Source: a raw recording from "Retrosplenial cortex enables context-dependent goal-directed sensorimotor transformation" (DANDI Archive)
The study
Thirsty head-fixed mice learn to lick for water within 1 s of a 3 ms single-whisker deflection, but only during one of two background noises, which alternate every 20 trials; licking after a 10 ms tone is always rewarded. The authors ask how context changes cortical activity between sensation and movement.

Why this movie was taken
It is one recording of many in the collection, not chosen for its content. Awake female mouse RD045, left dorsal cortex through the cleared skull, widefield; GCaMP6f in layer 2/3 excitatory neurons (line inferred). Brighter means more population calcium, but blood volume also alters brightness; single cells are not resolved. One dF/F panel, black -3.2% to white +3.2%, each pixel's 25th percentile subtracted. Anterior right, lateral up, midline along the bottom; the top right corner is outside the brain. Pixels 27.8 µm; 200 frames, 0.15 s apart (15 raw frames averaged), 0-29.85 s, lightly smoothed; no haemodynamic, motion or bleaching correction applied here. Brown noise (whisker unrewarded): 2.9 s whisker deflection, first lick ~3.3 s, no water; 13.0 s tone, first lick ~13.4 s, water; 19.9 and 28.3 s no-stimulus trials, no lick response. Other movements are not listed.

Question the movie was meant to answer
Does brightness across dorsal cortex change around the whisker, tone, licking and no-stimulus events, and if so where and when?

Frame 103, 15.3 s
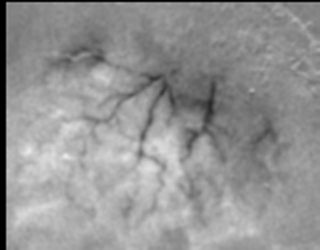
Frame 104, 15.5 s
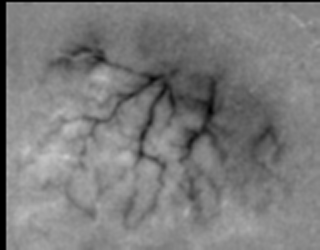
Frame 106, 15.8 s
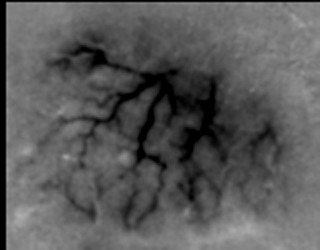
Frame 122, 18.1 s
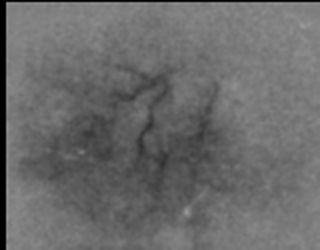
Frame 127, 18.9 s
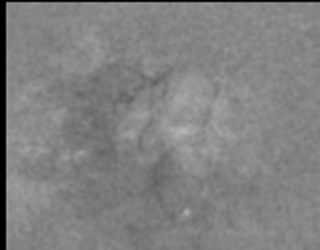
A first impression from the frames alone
The rewarded lick is followed by a far larger arterial response than the unrewarded lick. Seen: both licks drive central signal to the display ceiling. After the tone lick a branching tree darkens to the display floor (about 15.3-17 s), with the tissue around it; after the whisker lick there is only a dip of about 1% with faint branches. Known: active tissue dilates pial arteries, and added blood absorbs light. Inference: the vascular difference looks larger than the visible calcium difference, so drinking, reward arousal or sustained movement may add a non-local drive. Clipping hides the true calcium peak, which lasted longer and covered more area in the tone trial, so a simple scaled response is not excluded.

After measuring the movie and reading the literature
Blood surge after rewarded lick is not reward-specific
In one mouse, surface arteries darkened far more after one rewarded lick than after one unrewarded lick, but much of the same artery tree darkened similarly after one spontaneous movement with no water, so reward is not needed for it.

Not testable here, and said first: whether reward adds to the response at matched calcium and lick number. There is one usable rewarded event in this mouse, both extremes are clipped, and lick counts, pupil and a blood channel are missing.

Active cortex widens its surface arteries, and extra blood absorbs light. The observation is real. Both licks take limb cortex to about +2.8%. After the rewarded lick a branching tree, then the tissue, falls to the display floor; after the unrewarded lick tissue reaches only -0.66%. With an artery mask drawn from a different movie, the tree reaches -1.13% against -0.31%, noise 0.09%. Equal clipping keeps the difference. Movement doublets have gone before the darkest phase, so motion did not draw the tree. Averaging 15 frames and subtracting a percentile cannot make branches appear after one lick only; clipping does hide the true peaks and troughs.

The reward reading is weaker. The licks match only in clipped peak: activity lasted 1.80 against 0.75 s, with twice the area and almost five times the motion index.

The same mouse gives the decisive counterexample, one of one. In rec_16214659, over three seconds after a trial without lick response or water, a spontaneous movement with similar activity duration and area is followed by much of the same tree going dark, pattern correlation 0.75 unaligned. With equal clipping, vessel contrast is about equal in the two events: -1.27 and -1.18 with own masks, -0.94 and -0.91 with crossed masks. Reward is thus not necessary. Two further movies show vessel-patterned darkening without water, making three of four other calcium movies; rec_16214718 did not show a deep dip soon after its largest movement. GFP evidence is weak.

What speaks against simple scaling: the rewarded tissue dip has 2.5 times the area of the unrewarded movement's, spreads further forward, and exceeds a one-event kernel prediction nearly two-fold. A rewarded tone in another mouse also dipped with little visible motion. Longer licking and swallowing, hidden calcium, nonlinear coupling, or arousal could each explain this.

Seen: darkening, its shape, order and recurrence without water. Untested: dilation itself, and the cause.

The source paper analyses early baseline-subtracted activity; I found no vascular analysis in what I read. Nearest is PMC8802326, on fidgets driving haemodynamics; reward-scaled blood volume is known in monkey V1. This is a vivid case of known physiology and a caution for late, uncorrected brightness in these movies.

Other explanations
1) Reward or arousal drive adding to local response (about 15% as a contributor). For: two-fold excess tissue darkening, and wider spread (anterior patch -2.49% v -0.46% in the unrewarded movement). Against: vessel contrast about equal without reward; n = 1 rewarded event; drinking engages tongue/jaw cortex, so spread may be local. Needs pupil and matched trials; cannot be run here.
2) Longer licking and swallowing, with calcium hidden by clipping and overlapping blood (about 55% as the source of the excess). For: motion index stays high to about 15.2 s and tissue brightens again at 14.4-15.2 s while vessels darken. Against: no lick counts.
3) Nonlinear coupling (possible, overlaps with 2). Within RD045, events with positive area below 0.8 %.s leave dips no deeper than -0.55%. The paper opened shows escalation at 30 s, not at 2 s.
4) Motion artefact making the tree (<3%): movement doublets are gone by about 15.3 s, the tree is darkest at 15.6-17 s.
5) Display or baseline processing as the cause (<2%): equal clipping keeps the lick difference.

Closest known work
Nearest: PMC8802326 (opened, passages): fidgets and body motion are prime drivers of spontaneous haemodynamic signals in head-fixed mice, tied to neural activity. Same: awake mouse, movement-linked blood signal. Differs: review, no reward contrast. What is left as new: only a single-trial example in which a rewarded lick and an unrewarded movement darken much of the same arterial tree.
PMC7556878 (opened, passages): locomotion drives arterial dilation and pyramidal calcium in mouse somatosensory cortex; running, not licking.
PMC12119086 (opened, passages): GFP brightness changes at locomotion and stimuli and correlates inversely with vessel area; explains darkening, and why bright phases are not pure calcium.
PMC6493772 (opened, passages): monkey V1 blood-volume task responses modestly stronger with higher reward and not predicted by spiking; nearest to the reward reading, different species and slow periodic task.
PMC4922613 (opened, passages): global haemodynamics in mouse visual cortex correlate with pupil; no reward test.
PMC9780254 (opened, passages): arteriole dilation escalates in 30 s, not 5 s, whisker stimulation.
PMC7481125 (abstract only): retrograde dilation into pial arteries.

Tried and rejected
Block maps of preceding calcium against later dip: r only -0.19 to -0.43 within events, no better across events, so local versus global drive is undecided. Cross-mouse dip sizes: different floors, limb box not vessel-masked; used only for presence. Central high-pass s.d.: contaminated by motion. Corner motion index: debris and unequal gain, a rough guide only. Measurements against or weakening my reading: rec_16214718 large movement without a deep dip; RD057 dip at 13-15 s lacks the vessel pattern (r 0.09) though the mask contrast is -0.46; RD057's rewarded tone had little corner motion yet dipped -0.85% before the clip ended; in GFP the weak vessel event (-0.30, noise 0.06) had a self-made mask and other dips hardly matched it (r 0.22, 0.07), so my earlier GFP statement is narrowed. GFP also brightens by up to 2.6% above median, so bright phases are not pure calcium. Kernel model is scaled on one clipped event.

